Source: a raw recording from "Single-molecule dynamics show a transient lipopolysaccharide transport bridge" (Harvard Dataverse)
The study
The authors record single dye-labelled subunits (LptA, B, C, D or E) of the machine that carries LPS from the inner to the outer membrane, in bacteria inferred to be live Escherichia coli, by TIRF, which lights only the cell side next to the coverslip.

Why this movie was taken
It is one of many recordings made for tracking and spot lifetimes under several conditions. Grey spots are labelled LptC, the inner-membrane-anchored subunit (tag and dye unknown). Cells carry arabinose-inducible extra wild-type LptC, induced here according to the file name (concentration unknown); whether the extra copy is labelled is not stated. Uninduced controls exist. Single panel, no cell outlines, no stimulus during filming. 150 frames, 0.10 s apart, 0 to 15.2 s, the start of a 51 s recording; 30.7 µm spot-rich crop, 0.080 µm per pixel. Smoothed, static background subtracted, fixed contrast with the brightest objects saturated, no bleach or drift correction. Spots can vanish by bleaching, blinking or leaving the lit zone; some may be dye on glass. Brightness and counts are not comparable between movies.

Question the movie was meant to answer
How do individual labelled LptC spots behave over time, moving or staying in place, when extra wild-type LptC is induced?

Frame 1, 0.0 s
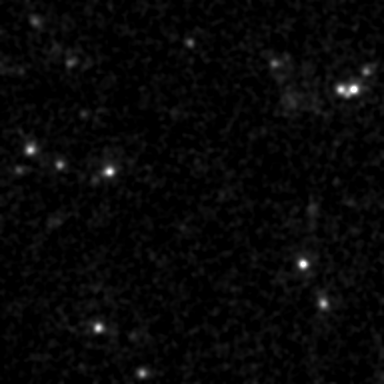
LptC belongs to the seven-protein machine that moves LPS from the inner membrane, where its synthesis finishes, to the cell surface. In work on E. coli, the ABC transporter LptB2FG uses ATP to extract LPS from the inner membrane and pass it to LptC, which is anchored there by a single helix. LptC's periplasmic domain hands LPS to LptA, and LptA connects to LptD/E in the outer membrane, forming a protein bridge. LptC in a complete bridge should be held nearly still by the outer-membrane end, whereas LptC outside a bridge should diffuse in the inner membrane. Motion can therefore report assembly. Extra wild-type LptC should compete for places on LptFG; if that copy is unlabelled, more labelled LptC may be left mobile.

At the start, labelled LptC is sparse enough to resolve: roughly a dozen compact spots of differing brightness, probably single molecules or small groups. Two bright ones lie about 1 µm apart with a weaker signal between them, close enough to share one cell, though no outlines confirm this. Fainter, spread-out patches may be LptC moving during the exposure, or signal deeper in the lit zone. One frame cannot separate bridge-bound LptC from diffusing LptC, or from dye on glass.

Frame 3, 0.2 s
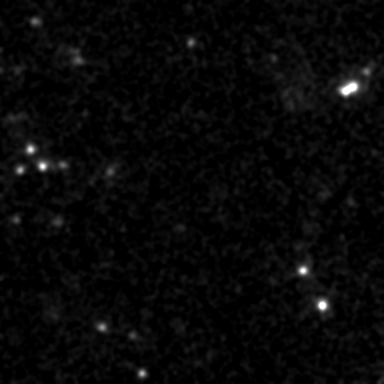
Labelled LptC already shows two behaviours, which suggests that some copies are held in place while others move in the inner membrane. Several spots hold position over these 0.2 s, including the brightest of the cluster of four, as expected for bridge-bound LptC. Dye on glass would look the same, and so might slow diffusion over so short a time. Another LptC shifts about 0.5 µm in two steps of roughly 0.25 µm while other spots stay put, so stage drift cannot explain it. Such steps are plausible for a membrane protein not anchored by an outer-membrane partner.

One bright LptC becomes a diffuse smear, then a weaker spot near its original place. It may have moved and slowed, or blinked or bleached beside another molecule. A new LptC spot appears within the cluster and brightens, through arrival, slowing or dye recovery. The bright pair now joins into one elongated signal, probably several LptC molecules rearranging in a small region; saturation hides their individual paths.

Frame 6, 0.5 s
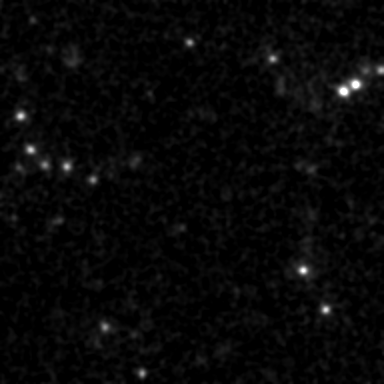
Some labelled LptC now appears to leave the diffusing pool and become confined, perhaps by joining a bridge, although 0.1-0.2 s of stillness cannot establish binding. Beside the cluster of four, one LptC sharpens where there had been only a faint, spread-out patch at 0.2 s; another is weak at 0.3 s and compact by 0.4 s. Both then hold position. Slowing concentrates a molecule's light in this way, but dye recovery or entry into the lit zone could do so too.

Other LptC stays mobile or is only briefly held. A cluster member apparently moves about 1 µm in one frame, then signal returns near its starting point and fades, so two molecules may be involved. Elsewhere, a bright LptC shifts about 0.4 µm and dims while its neighbour stays put, and one spot lasts just two frames, from unbinding or dye loss.

The bright pair re-separates to about 1.1 µm, suggesting two persistent, locally mobile groups rather than lasting association.

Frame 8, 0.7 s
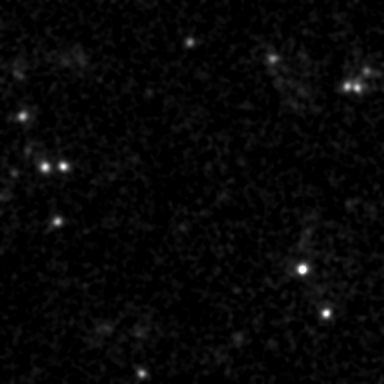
Labelled LptC keeps switching between compact, nearly still states and dim or spread-out ones, while a subset stays put. Three isolated LptC spots barely shift, as expected if the outer-membrane end of a bridge holds them, though dye on glass would do the same.

Within the left-hand cluster, one LptC stays in place and brightens, but an outlying one becomes a faint smear by 0.6 s and is lost by 0.7 s. Another holds until 0.6 s, then nearly vanishes. The smear fits release into the diffusing pool; the abrupt loss fits bleaching or blinking equally well. Just below the cluster, a faint patch sharpens in place, probably a mobile LptC slowing or a dye recovering.

The bright pair dims and closes from about 1.1 to 0.8 µm, supporting local mobility rather than fixed anchoring. Elsewhere, one bright LptC moves about 0.3 µm, mostly in one frame, then nearly stops while its neighbour stays still. It remains compact, so being compact alone does not prove bridge binding.

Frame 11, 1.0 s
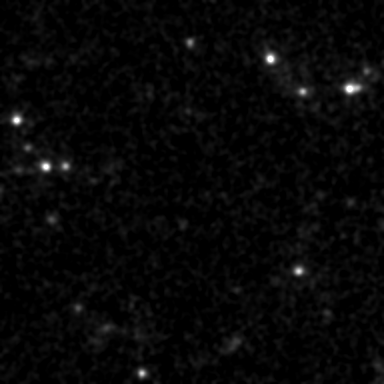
Labelled LptC continues to exchange between spread-out and compact signals, with the clearest apparent slowing so far. Between the isolated upper-right spot and the bright pair, a diffuse patch gives way to a faint spot by 0.9 s and a clear one by 1.0 s. An LptC that joins a bridge already tied to the outer membrane would do this; binding LptFG alone should slow it only modestly, because that complex would still diffuse in the inner membrane. Dye recovery is an alternative.

Compact LptC is not necessarily anchored. The spot just below the left-hand cluster, which had sharpened in place, shifts about 0.5 µm and fades, so any capture was brief. The cluster's uppermost LptC moves about 0.6 µm in growing steps yet stays bright, so it is probably diffusing slowly, while a neighbour holds its position. Two isolated spots also stay still.

Another cluster LptC dims sharply in one frame but barely moves, probably through dye loss. A lower-right LptC that had been creeping until 0.7 s nearly vanishes by 0.8 s; bleaching, blinking or release could explain it. The bright pair keeps shifting locally.

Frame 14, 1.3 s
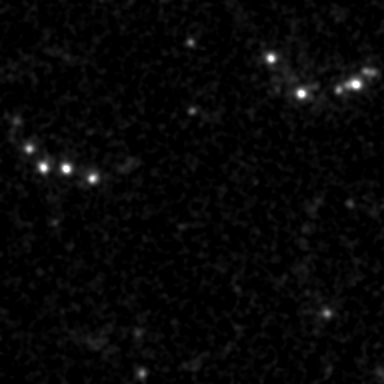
Labelled LptC again seems to pass from a spread-out to a confined state, and this time the stillness lasts. The LptC that sharpened by 1.0 s, between the isolated upper-right spot and the bright pair, stays within about 0.2 µm and brightens, strengthening the case for confinement, perhaps in a bridge; in other work, inner-membrane proteins that connect to outer-membrane partners take on their restricted motion (PMC5852019). At the right end of the left-hand cluster, another rises from barely visible to bright over 0.3 s, almost in place. That gradual rise fits progressive confinement, but entry into the lit zone or dye recovery could also cause it. Its cluster neighbour brightens in one frame, perhaps because a second LptC joined it.

Losses are abrupt: an isolated LptC at lower right disappears by 1.1 s, and the cluster's uppermost one, still until 1.2 s, nearly vanishes by 1.3 s. Bleaching, blinking or fast release would look alike. A second lower-right LptC was already faintly present 4 µm away, so it is probably a separate molecule.

The bright pair spreads to about 1.4 µm with signal between, suggesting at least three mobile LptC molecules.

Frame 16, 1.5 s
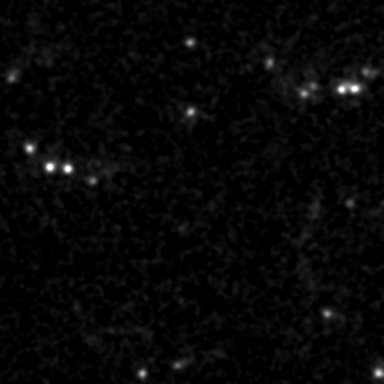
Compact LptC continues to split into molecules that are held and molecules that creep. In the left-hand cluster, one bright LptC moves about 0.5 µm toward its neighbour in two similar steps, while that neighbour and the upper LptC barely shift, so it is probably diffusing slowly rather than anchored to the outer membrane. The bright pair closes from about 1.4 to 1.0 µm, again locally mobile.

The LptC thought to have been captured by 1.0 s still stays within about 0.2 µm but dims sharply at 1.5 s; a second faint LptC has appeared about 1 µm away. The isolated upper-right LptC dims in the same frame after creeping about 0.4 µm, which weakens its case for anchoring. Loss of one dye from a small group or partial blinking could explain either, and because other LptC stays bright, a general illumination drop is unlikely.

At the lower-right edge, LptC brightens over two frames almost in place, consistent with slowing, dye recovery or entry into the lit zone.

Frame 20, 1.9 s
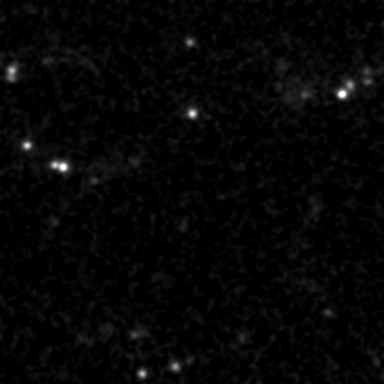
Labelled LptC in the upper-right area loosens or loses dye without clearly leaving its site. The molecule thought captured by 1.0 s, already dimmed, is a weak spot at 1.6 s, a smear at 1.7 s and little more than haze at 1.8 s; by 1.9 s a faint spot is back within about 0.1 µm. The surrounding light does not rise as the spot fades, so release into the membrane is not established. One LptC blinking in place, or brief loosening and recapture, fits as well. The isolated upper-right LptC is lost by 1.6 s, with faint haze left nearby.

The bright pair resolves into three spots at 1.8 s, supporting the earlier inference of at least three LptC molecules; one is lost by 1.9 s. In the left-hand cluster, two bright LptC approach from about 1.5 to 0.7 µm, both moving, so the neighbour called nearly still at 1.5 s is also mobile.

Two spots, at top centre and bottom, stay put. One at lower right fades in place, favouring dye loss over release.

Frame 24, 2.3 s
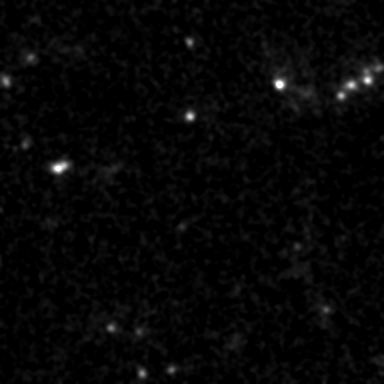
Labelled LptC again passes from roaming to held, with the clearest example so far. In the upper-right area, a diffuse haze at 2.0 s is replaced by a bright, compact LptC at 2.1 s that stays within about 0.2 µm to 2.3 s. The spot forms without any rise in the total light of that area, as expected if an LptC already present stops roaming, perhaps on joining a bridge. One frame later the area's light nearly doubles, so another dye or molecule probably adds to the saturated signal. A weaker LptC at lower left emerges from haze in the same way and holds position.

Beside the bright newcomer, the faint LptC flickers at its site until 2.2 s, then is broader and about 0.3 µm away at 2.3 s. Loosening or partial dye loss would look alike.

The bright pair, mobile earlier, now barely shifts for 0.4 s, so its mobility is intermittent. More LptC sharpens beyond it, forming a 3.7 µm row that may follow one or two cells. In the left-hand cluster, one LptC fades almost in place, favouring dye loss. The top-centre and bottom spots remain still.

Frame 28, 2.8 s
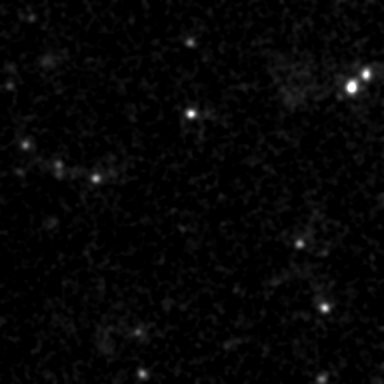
Labelled LptC again gains and loses confinement, and the bright upper-right molecule shows that confinement ends too. It stays within about 0.2 µm from 2.1 to 2.7 s, dims over several frames and is lost by 2.8 s. Dimming in place fits successive dye losses from a small group or stepwise departures; the nearby haze was already there, so it does not prove release. At lower left, one LptC spreads into a faint smear by 2.4 s, which fits release better.

Captures look similar to before: beside the left-hand cluster, persistent haze gives way to a faint LptC at 2.7 s and a clear one at 2.8 s. At lower right, one LptC gives way to faint, spread-out signal at 2.6-2.7 s, then returns within about 0.2 µm of its place. That could be brief release and recapture at one site, another LptC filling it, or blinking.

In the row, two LptC signals coalesce by 2.7 s while another creeps about 0.5 µm, so these are not rigidly anchored. The top-centre and bottom LptC stay put.

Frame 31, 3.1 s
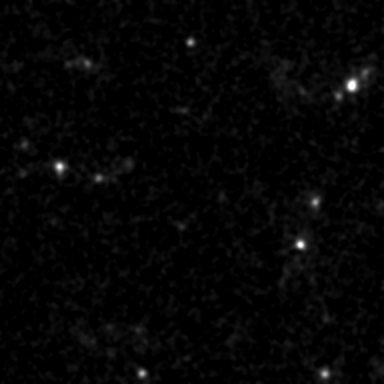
Labelled LptC is both lost from and gained by the held state in this interval. The bright LptC below the top-centre spot dims by half at 2.9 s while still compact, is faint and broad at 3.0 s and only a faint streak by 3.1 s. Light around it falls along with the spot instead of spreading outward, so dye loss is at least as likely as release. At right, faint haze gives way to a broad LptC spot at 3.0 s and a compact one within about 0.2 µm at 3.1 s, probably a molecule slowing, though one frame cannot establish that it joined a bridge. Its lower neighbour stays in place but brightens.

In the left-hand cluster, two faint, adjoining LptC signals become one bright spot over 0.2 s almost in place, through confinement or several molecules gathering. In the row, one LptC weakens to a smear while its bright partner barely moves.

At lower right, LptC disappears abruptly by 3.0 s without clear haze, so dye loss is at least as likely as release. The top-centre and bottom spots have not moved since 0.0 s. They stand alone, without the rod-shaped haze that roaming LptC leaves over cells, so dye on glass is more likely than a bridge.

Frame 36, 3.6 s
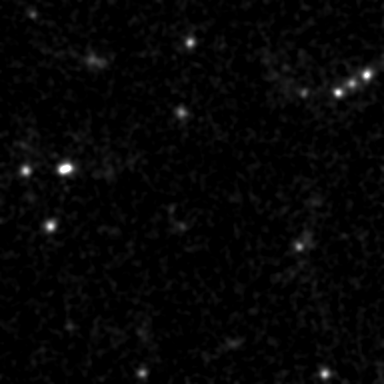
Labelled LptC again exchanges between compact and diffuse or dark states, with gains and losses close together. In the left-hand cluster, the right-hand LptC is compact at 3.2 s but only haze by 3.3 s; about two-thirds of the light around it goes in the same frame, so dye loss rivals release. Its bright neighbour dims, then resolves into two LptC signals about 0.8 µm apart that brighten and converge into one by 3.6 s. They need not be bound to each other.

At far left, one LptC brightens gradually in place from 3.3 s, fitting confinement. Another, below the cluster, appears abruptly at 3.4 s and then holds, so dye recovery or fast capture is possible.

At right, the LptC that had just slowed is replaced by a faint streak by 3.3 s, so any capture was brief. Below the top-centre spot, LptC returns close to its old place at 3.2 s, as blinking would give, fades, and reappears at 3.6 s about 0.6 µm away, through movement or a second molecule.

In the row, the bright middle LptC dims as its flanking neighbours brighten, leaving three nearly stationary spots. The top-centre and bottom spots remain still.

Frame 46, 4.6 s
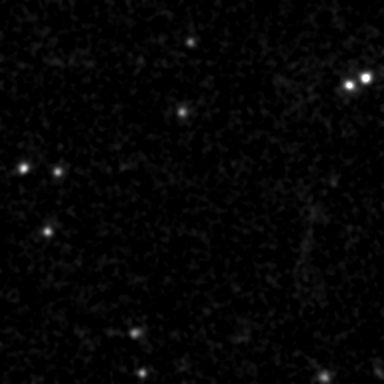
Labelled LptC keeps moving between held and roaming states, and several sites lose and regain signal. In the left-hand cluster, the merged signal resolves by 4.1 s into two LptC signals about 0.9 µm apart. The bright one is gone by 4.6 s, while its weaker partner stays put, so they were not moving as one complex.

The far-left LptC fades over about 0.5 s, then returns within 0.3 µm. Blinking could explain this, as could release and refilling of the same site. Below the top-centre spot, LptC also flickers in place, favouring blinking there.

At lower left, haze sharpens into LptC that holds position, again suggesting capture. At right, LptC brightens, vanishes by 4.1 s and leaves only a faint streak, compatible with roaming molecules in one cell.

In the row, LptC coalesces, then two spots appear 1.5 µm apart by 4.6 s, through movement or recovery of the dimmed middle LptC. The top-centre and bottom LptC remain still.

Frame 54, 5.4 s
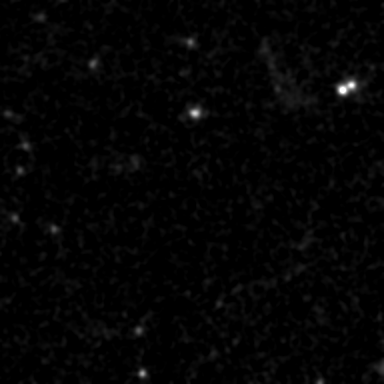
Labelled LptC shows that slow movement need not involve full release. Below the top-centre spot, LptC stays put until 5.0 s, then moves about 1.1 µm by 5.4 s in four similar steps of roughly 0.3 µm. It stays compact throughout, though it dims for one frame before brightening. That is diffusion of a trackable molecule rather than loss into haze followed by recapture, and it argues against blinking in place here, unless a second molecule replaced it.

In the left-hand cluster, two bright LptC about 2.7 µm apart both dim at 5.1 s; one is lost by 5.3 s and the other persists weakly. Haze nearby predates this, so it does not prove release. At upper left, LptC sharpens at 5.1 s and then holds, another possible capture.

In the row, two LptC close from about 1.5 to 0.8 µm, but three appear at 5.3 s before the outermost is lost, so this is partly turnover. Beside them, an elongated haze persists, as expected for LptC diffusing along a cell. The top-centre and bottom spots remain still.

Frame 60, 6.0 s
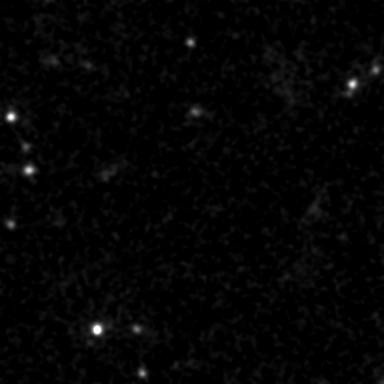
Labelled LptC enters the slow state gradually here, and slow does not mean fixed. At lower left, where haze preceded it, a faint LptC sharpens at 5.6 s and brightens to saturation by 5.9 s. Meanwhile it creeps about 0.6 µm, then nearly stops by 6.0 s, while its neighbour stays put. Progressive slowing fits, but such a bright signal may include several molecules.

In the left-hand cluster, another LptC creeps about 0.7 µm while brightening, so it is probably not anchored to the outer membrane. One at the far-left edge brightens and then stays nearly in place. Below them, LptC almost vanishes for one frame at 5.9 s and returns, favouring blinking.

The LptC below the top-centre spot holds until 5.9 s, then dims and broadens, perhaps beginning release. At upper left, one LptC fades to haze and another disappears abruptly by 5.7 s.

In the row, the bright pair coalesces, then loses signal, as another LptC settles about 2 µm away. The top-centre and bottom LptC remain still.

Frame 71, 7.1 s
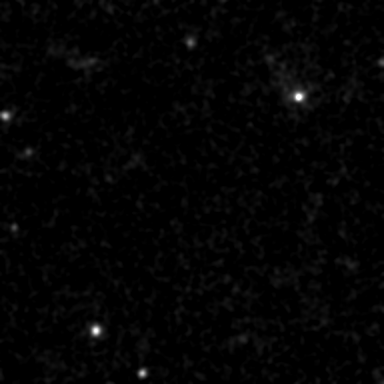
Labelled LptC again goes from roaming to held, this time in two stages. In the upper-right haze, a faint LptC stays within about 0.1 µm from 6.2 to 6.5 s. A broad patch then appears about 1.5 µm away at 6.7 s and sharpens to saturation by 6.9 s, fitting brief capture, release and renewed slowing, although a second LptC may have arrived.

In the row, LptC shifts about 0.7 µm, brightens, holds until 6.7 s and is lost by 6.9 s. It lies over 4 µm from the newcomer, too far for plausible membrane diffusion in 0.2 s, so these are probably different molecules.

In the left-hand cluster, LptC signal alternates between two sites about 1.8 µm apart; both were occupied at 6.0 s, so independent blinking or turnover rivals hopping. At lower left, LptC dims and recovers almost in place, suggesting blinking or exchange.

LptC below the top-centre spot sharpens again by 6.5 s, so its broadening at 6.0 s was not lasting release; it disappears by 6.7 s. The top-centre and bottom LptC remain still.

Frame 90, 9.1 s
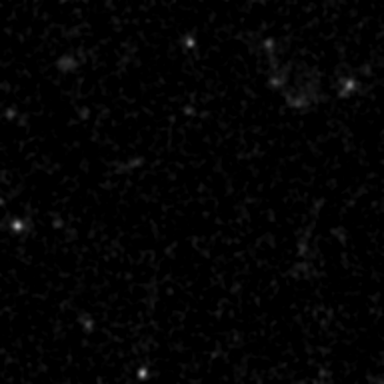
Labelled LptC in the upper-right area loses one held molecule and gains brief new stops. The LptC that settled at 6.9 s creeps about 0.5 µm, dims over several frames and is lost by 8.0 s. The surrounding haze predates this loss, so dye loss rivals release. That haze is 3-4 µm across within one 0.1 s exposure, wider than one membrane protein is likely to travel, so several dim LptC or cell background must contribute. From 8.1 s a faint LptC stands in it and stays within about 0.3 µm to 9.1 s; by 8.8 s a second is clear 2.5 µm away, then both weaken.

Nearer the right edge, two LptC spots stand about 1.7 µm apart from 8.2 to 8.5 s. The inner one then brightens as the outer one fades, through movement between them or independent blinking.

The lower-left LptC nearly fades at 8.5 s, recovers, then fades again while creeping about 0.8 µm overall, so it is probably not firmly anchored. At far left, an intermittent LptC brightens by 8.0 s and then stays within a few tenths of a micrometre. The top-centre and bottom spots remain still, now for 9 s.

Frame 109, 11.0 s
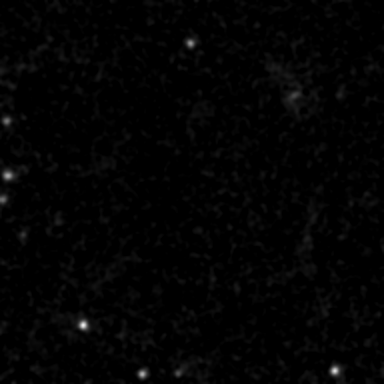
Labelled LptC now gathers at the far-left edge, where several copies become compact and creep while one is lost. The uppermost brightens to saturation by 9.7 s, then dims by 10.7 s, creeping about 0.6 µm, so it is probably slowed rather than anchored. Of two LptC below it, the upper wanders about 0.5 µm from 10.0 s while a neighbour approaches it; the lower keeps within about 0.3 µm but flickers. The lowest, nearly still until 10.4 s, shifts about 0.5 µm and fades by 11.0 s; the light around it falls too, so dye loss rivals release.

Several lost signals return near the same place. The lower-left LptC is undetectable by 9.4 s, then reappears about 0.3 µm away by 10.1 s and brightens. Blinking would do this; so might another LptC refilling a site whose outer-membrane partner barely moves. In the upper-right area, LptC sharpens by 9.8 s, holds within about 0.3 µm and is lost by 10.7 s.

Near the right edge and below the top-centre spot, LptC is lost by about 10.2 s, through dye loss or release. A bright LptC appears at lower right by 10.2 s and then creeps. The top-centre and bottom spots remain still, now for 11 s.

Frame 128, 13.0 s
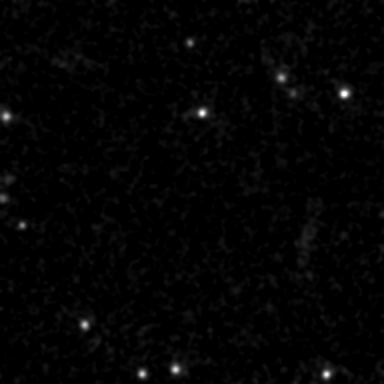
Labelled LptC appears abruptly in the upper-right area, where haze has persisted since 11.0 s. A faint spot sharpens by 12.6 s, flares to saturation at 12.7 s while the light of the whole area doubles, then dims by nearly half to 13.0 s, staying within about 0.2 µm. Capture of one roaming LptC would not add that much light, so dye recovery, entry into the lit zone or several molecules must be considered. Near the right edge, LptC brightens while creeping about 0.5 µm, so it is slow rather than fixed. Below the top-centre spot, a bright LptC appears between 12.4 and 12.6 s without clear haze just before, then creeps about 0.5 µm.

At lower right, LptC creeps about 0.7 µm by 11.6 s, then nearly stops and brightens, while the newly bright LptC beside the bottom spot keeps creeping. The lower-left LptC nearly fades at 11.6 s and returns in place, again favouring blinking or site refilling.

At far left, one of the LptC at the edge is only a blur by 13.0 s, so any hold was temporary. Elongated haze at right still fits freely diffusing LptC. The top-centre and bottom spots remain still, now for 13 s.

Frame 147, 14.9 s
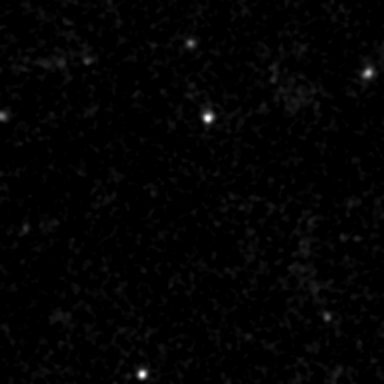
Labelled LptC in the upper-right area is lost again, so the hold seen at 13.0 s was brief. The molecule brightens until 13.4 s, then gives way in one frame to haze and faint spots by 13.6 s. The light of the whole area halves in that frame, so dye loss or departure from the lit zone fits better than release among the haze. About 1.5 µm away, LptC signal flares at 14.3 s within about 0.3 µm of where a weaker spot had flickered since 13.0 s, then fades to haze by 14.9 s. One site repeatedly capturing LptC could do this, as could blinking.

Near the right edge, a second LptC appears 2.4 µm from the first by 13.9 s and saturates by 14.6 s, when the first is lost. Because both coexist, this is not a simple jump.

The lower-left LptC fades in place, favouring dye loss. Below the top-centre spot, LptC disappears by 14.3 s and returns about 0.5 µm away, through movement or replacement. The top-centre and bottom spots have now stayed still for about 15 s, without haze around them, as dye on glass would; bridge-bound LptC is less likely.

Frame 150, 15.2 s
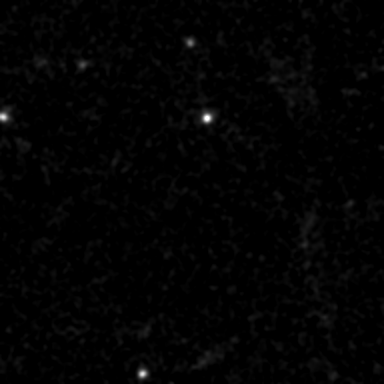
Labelled LptC loses compact molecules here while others stay, so turnover continues to the end of the clip. Near the right edge, the bright LptC dims, then collapses within one frame to faint residual signal by 15.0 s; dye loss or fast release would both fit. At lower right, LptC becomes compact only at 14.9 s, broadens at 15.0 s and is haze by 15.2 s, so it probably slowed for just 0.1-0.2 s. In the elongated haze at right, a blurred LptC concentrates at 15.0 s, then disperses, probably another brief slowing without lasting capture.

The upper-left LptC creeps about 0.5 µm while staying compact, so it is slow rather than anchored. LptC at the far-left edge brightens, perhaps as it comes fully into view. The top-centre and bottom spots remain still, as they have from the start.

Labelled LptC on cells thus shows roaming and temporary slowing. The motion that lasts throughout the clip without change is seen only in the two spots that lack surrounding cell haze, so it is probably not a third LptC state. Whether the induced extra LptC displaces labelled copies from bridges needs the uninduced controls.

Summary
LptC, anchored in the inner membrane, accepts LPS from LptB2FG and passes it to LptA, which, in work on E. coli, connects to LptD/E in the outer membrane. Inner-membrane proteins that connect to outer-membrane partners take on their restricted motion (PMC5852019), so LptC in a complete bridge should stay within a small region, while LptC outside one should diffuse. Averaged over time, hazy LptC signal outlines rod-shaped cells. On them, compact LptC mostly creeps, at about 0.05 µm²/s on average for spots that can be followed, and some is confined for a while. Haze probably sums several roaming or dim LptC with cell background. Some molecules seem to switch: in the upper-right area, one sharpens by 1.0 s and dims in place by 2.3 s; another condenses from haze at 2.1 s, holds until 2.7 s and is lost; a third settles at 6.9 s and is gone by 8.0 s. Two spots, at top centre and bottom, keep the same place and similar brightness from 0.0 to 15.2 s, but lie off the hazy rods, so they are probably dye on glass. Bright compact spots on cells fall from about ten at 0.0 s to about three near 7.5 s, return to about nine near 13 s, and end at two. Dye loss, blinking, arrival and slowing probably all contribute.

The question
The movie answers this partly. With extra LptC induced, labelled LptC on cells does not behave uniformly. One beside the bright pair stays within about 0.1 µm (0.0-2.2 s); some is confined more loosely (upper right, 1.0-2.2 and 2.1-2.7 s; lower left, within about 0.2 µm, 10.1-13.8 s); most other compact LptC creeps (below top centre, 5.0-5.4 s) or belongs to the haze. None can be followed as still for the whole clip. Slowing is best supported at 2.1 s, when a spot forms without added light. Release is weakly supported: spots that spread (3.0 s) or end abruptly (3.3, 13.6 s) usually lose light as well, which fits dye loss. Whether extra LptC displaces labelled copies cannot be judged without uninduced controls, and true binding times cannot be judged without dye-lifetime measurements.

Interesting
First, many LptC spots are slow but not fixed, such as the one at lower left creeping 0.6 µm at 5.6-5.9 s. They could be LptC on LptB2FG without an outer-membrane connection, or small groups. Creep is clear; this identity is a guess. Two-colour tracking of LptC with LptF or LptD, and tracking after LptA depletion, would test it.

Second, LptC signal recurs near earlier sites. At the end of one upper-right rod it becomes compact in at least five separate episodes (from 0.9, 3.3, 6.7, 9.8 and 13.2 s) within about 0.5 µm. Long-lived outer-membrane partners might repeatedly capture LptC, or a cell pole, or two overlapping cell ends, might favour compact signal. Confidence in the recurrence is moderate, in its cause low. Comparing fixed cells, or labelling LptC in two colours to see exchange at one site, would help.

Third, the stillest spots are the least informative about bridges. The two that outlast all others move only about 0.02-0.03 µm within a second, whereas compact LptC on cells typically wanders 0.1-0.3 µm. In other work, an outer-membrane transporter explores a region about 0.18 µm in radius (PMC5147803), so perfect stillness need not be expected of a bridge. Cell outlines, unlabelled-cell controls and filming at several frame intervals would separate glass, bridges and bleaching.

